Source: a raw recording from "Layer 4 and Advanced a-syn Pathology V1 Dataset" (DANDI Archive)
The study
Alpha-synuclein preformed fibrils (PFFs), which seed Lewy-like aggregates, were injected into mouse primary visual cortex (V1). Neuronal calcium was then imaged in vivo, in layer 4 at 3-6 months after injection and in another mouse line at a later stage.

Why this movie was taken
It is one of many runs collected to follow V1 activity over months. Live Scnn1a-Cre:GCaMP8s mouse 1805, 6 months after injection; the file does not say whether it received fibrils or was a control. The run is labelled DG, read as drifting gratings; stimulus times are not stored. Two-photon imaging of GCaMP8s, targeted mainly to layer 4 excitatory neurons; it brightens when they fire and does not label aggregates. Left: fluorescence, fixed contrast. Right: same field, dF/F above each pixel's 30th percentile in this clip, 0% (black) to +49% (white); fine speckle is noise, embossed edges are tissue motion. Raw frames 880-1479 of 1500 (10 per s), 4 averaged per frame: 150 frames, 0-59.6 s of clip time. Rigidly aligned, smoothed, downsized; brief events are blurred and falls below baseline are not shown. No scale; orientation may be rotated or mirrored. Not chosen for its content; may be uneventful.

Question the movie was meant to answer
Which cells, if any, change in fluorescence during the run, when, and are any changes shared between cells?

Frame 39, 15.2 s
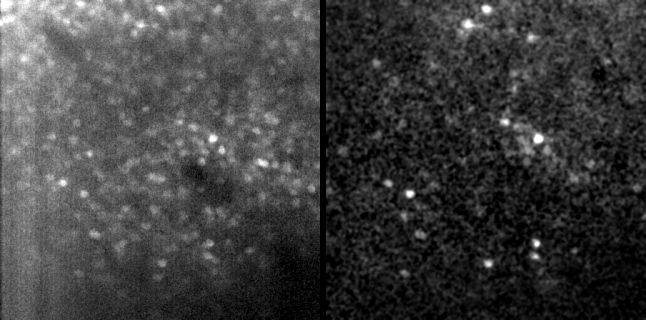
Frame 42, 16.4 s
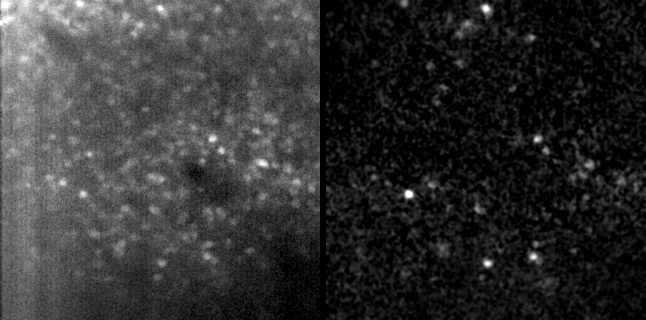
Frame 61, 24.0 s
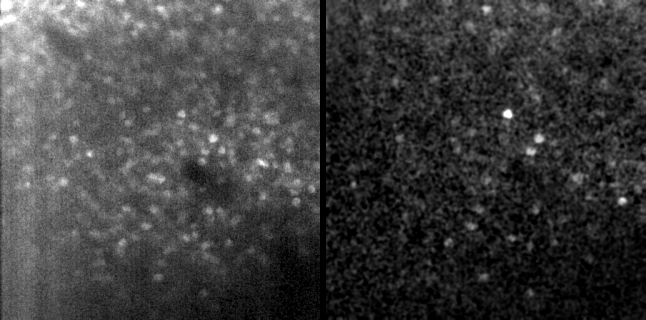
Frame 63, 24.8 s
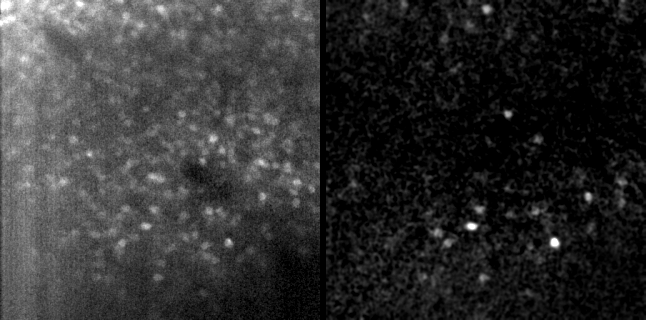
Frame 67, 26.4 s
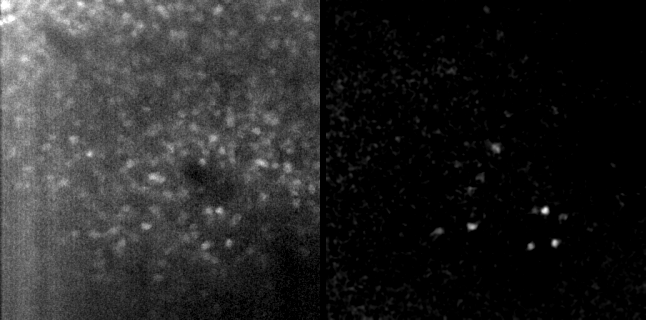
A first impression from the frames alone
Some neurons appear as dark holes in the shared lift, at positions where the same cells fire strongly at other times. Frames: small soma-sized dark spots appear within the raised haze at about 15.2 and 18.4 s (the high far-side cell that is active from about 27 to 39 s), 27.2 s and probably 30.4 s (the soma just above the gap that leads at 35 s), 32.0 and 54.4 s (the flank cell), and 47.2 s (the gap-edge cell). These cells do not take up the lift and sit at or below their own baseline while the surrounding neuropil brightens. Established knowledge: V1 neurons can be suppressed by non-preferred stimuli or by the surround, and a bright soma dilutes added haze in dF/F. Inference: the holes could mark active suppression of non-preferred cells during shared input. They could also come from a high 30th-percentile baseline in often-active cells, or from a focus change.

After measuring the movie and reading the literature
Dark holes mostly mark quiet, not suppressed, cells
The small dark holes in the brightness-change movie are real and mostly sit on nerve cells, but they are no more common than expected when cells that happen to be quiet, judged against a baseline raised by their own firing, meet a brightening of the tissue around them; rare one-off silencing was not ruled out.

Three tests this claim needs could not be run: alignment to the gratings, 10 Hz soma traces and a z reference. Suppression at a single lift is also poorly detectable here: 16 of 40 injected cases were found.

Layer 4 neurons in this clip sit in a diffuse glow that brightens repeatedly, and soma-sized dark spots appear in it. The spots are there: in 7 of 7 frames the deepest one lies on or within 6 px of a cell. Two are off-centre, and at 47.2 s the deepest hole is (146,226), not the gap-edge cell, which merely stays at 0%.

The claim that the cells do not take up the lift fails for 3 of 5 on-soma holes. The far-side cell at 18.4 s gained 53 raw units (ring 56), and the cell above the gap gained 61 and 59 (ring 59 and 47). The flank cell, decaying from activity, and (146,226) did fall. Against their own 10th percentile, 4 of 5 on-soma holes are positive.

Are holes more common than chance overlap of quiet spells and lifts? No. Shifting each cell's neuropil-corrected trace in time gives 154 [128-189] hole cell-frames; the movie has 116. Real counts are below the null mean in 6 of 6 movies and below its 95% range in 5. Measured from the soma's own 10th percentile, only 3 holes remain. At the fitted coefficient 0 of 161 main cells relate negatively to haze; injected suppression repeated at every lift was found in 16 of 20. None of the five named cells has more holes than its null. The soma floor rises with haze in all six movies.

Some measurements lean the other way. f47, f119 and an off-soma spot at f39 reach their lowest corrected values, by about 2 noise units at most. Deep negative events sit above the null mean in rec_16239332 (19 against 10.4 [1-19]) and rec_16239316 (104 against 66 [7-123]), within or at the edge of range. Baseline elevation predicts holes only weakly (rho 0.20).

The best account (about 85%, inferred) is ordinary: a cell between bouts, scored against a baseline raised by its own firing, beside brightening tissue. The per-pixel baseline and the black clip at 0% of the display help to make the hole; four-frame averaging could hide brief falls. The cause of the lift is untested. The claim covers these six clips only.

The record does not mention it and no associated paper was found. Coherent V1 neuropil modulation is published (PMC5519560), as is soma-neuropil divergence in layer 4 (PMC6971207). Little is new.

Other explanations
1. Active suppression of these cells at lifts, stimulus- or surround-driven: about 5%. For: f47 and (146,226) at f119 reach the lowest residual of their traces at coefficient 1.0-1.27 (0.5-1.9 noise units below p5); two of five on-soma holes do fall in raw units; power for one-off events is low (16 of 40). Against: no excess of holes, no repeated negative relation in the five named cells, raw soma rising in 3 of 5.
2. Dilution of added haze in a bright soma: a contributor, not sufficient. For: +61 on about 500 is a smaller fraction than +59 on a dimmer ring. Against: two of seven holes are off the bright soma centre.
3. Lateral displacement: about 2%; shifts <=0.4 px. It could contribute to the two off-centre holes.
4. Axial shift: not excluded as the source of the lift; about 5% as the cause of the holes. Correlation percentiles of hole frames are 11-85, the lowest at f119; no z-stack.
5. Photon noise alone: unlikely, since 7 of 7 holes are the deepest spot in their frame at about 4 SD; it may deepen them.
6. Display processing: contributes directly. The per-pixel p30 baseline is part of the explanation, and clipping at 0% turns small negatives and quiet cells alike black.

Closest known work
Nearest, PMC5519560 (opened, passages): layer 2/3 V1 with gratings. Same: shared, spatially coherent neuropil modulation that must be separated from somata (contamination about 0.6). Differs: layer, indicators, and no dark holes in the passages read. What is left as new is only a description of how this looks in a p30 dF/F display.
PMC6971207 (opened, passages): Scnn1a layer 4 V1; somatic responses fall with familiarity while neuropil responses rise, so the two can truly diverge. Differs: across days, known stimuli, averaged, endoscope.
PMC8815790 (opened, passages): methods for removing background fluctuations and neighbour contamination. Differs: about false positive transients.
PMC7616379 (opened, passages): sensory input suppresses non-coding neurons. Differs: barrel cortex layer 2/3, trial-aligned.
PMC8643497 (opened, passages): cortical two-photon imaging after fibrils with neuropil correction and a low-percentile baseline. Differs: striatal seeding; only a methods passage was returned.
PMC5289925, PMC5030095, PMC6305597: search results only, not opened.

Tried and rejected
A check excluded the two brightest named cells for saturation and matched wrong neighbours for f69, f77, f81 and f137; those lines are discarded and the cells were measured in checks. A check centres for flank and above-gap were 1-3 px off; a check values are used. The first version of this report said that the holes surviving p10 were no more than chance before that was tested; a check tested it with soma p10 and ring p30, a different rule from the 56 of a check, so the two counts are not interchangeable and the p10/p10 set itself has no null. In hole frames the soma is falling in 51-79% of cases (main 67%); this leans towards suppression but holes are selected for low soma values. Coefficient 0.7 leaves shared signal in the residual and has weaker power (10 of 20). Calcium values are reconstructed from 8-bit, 4-frame averages.

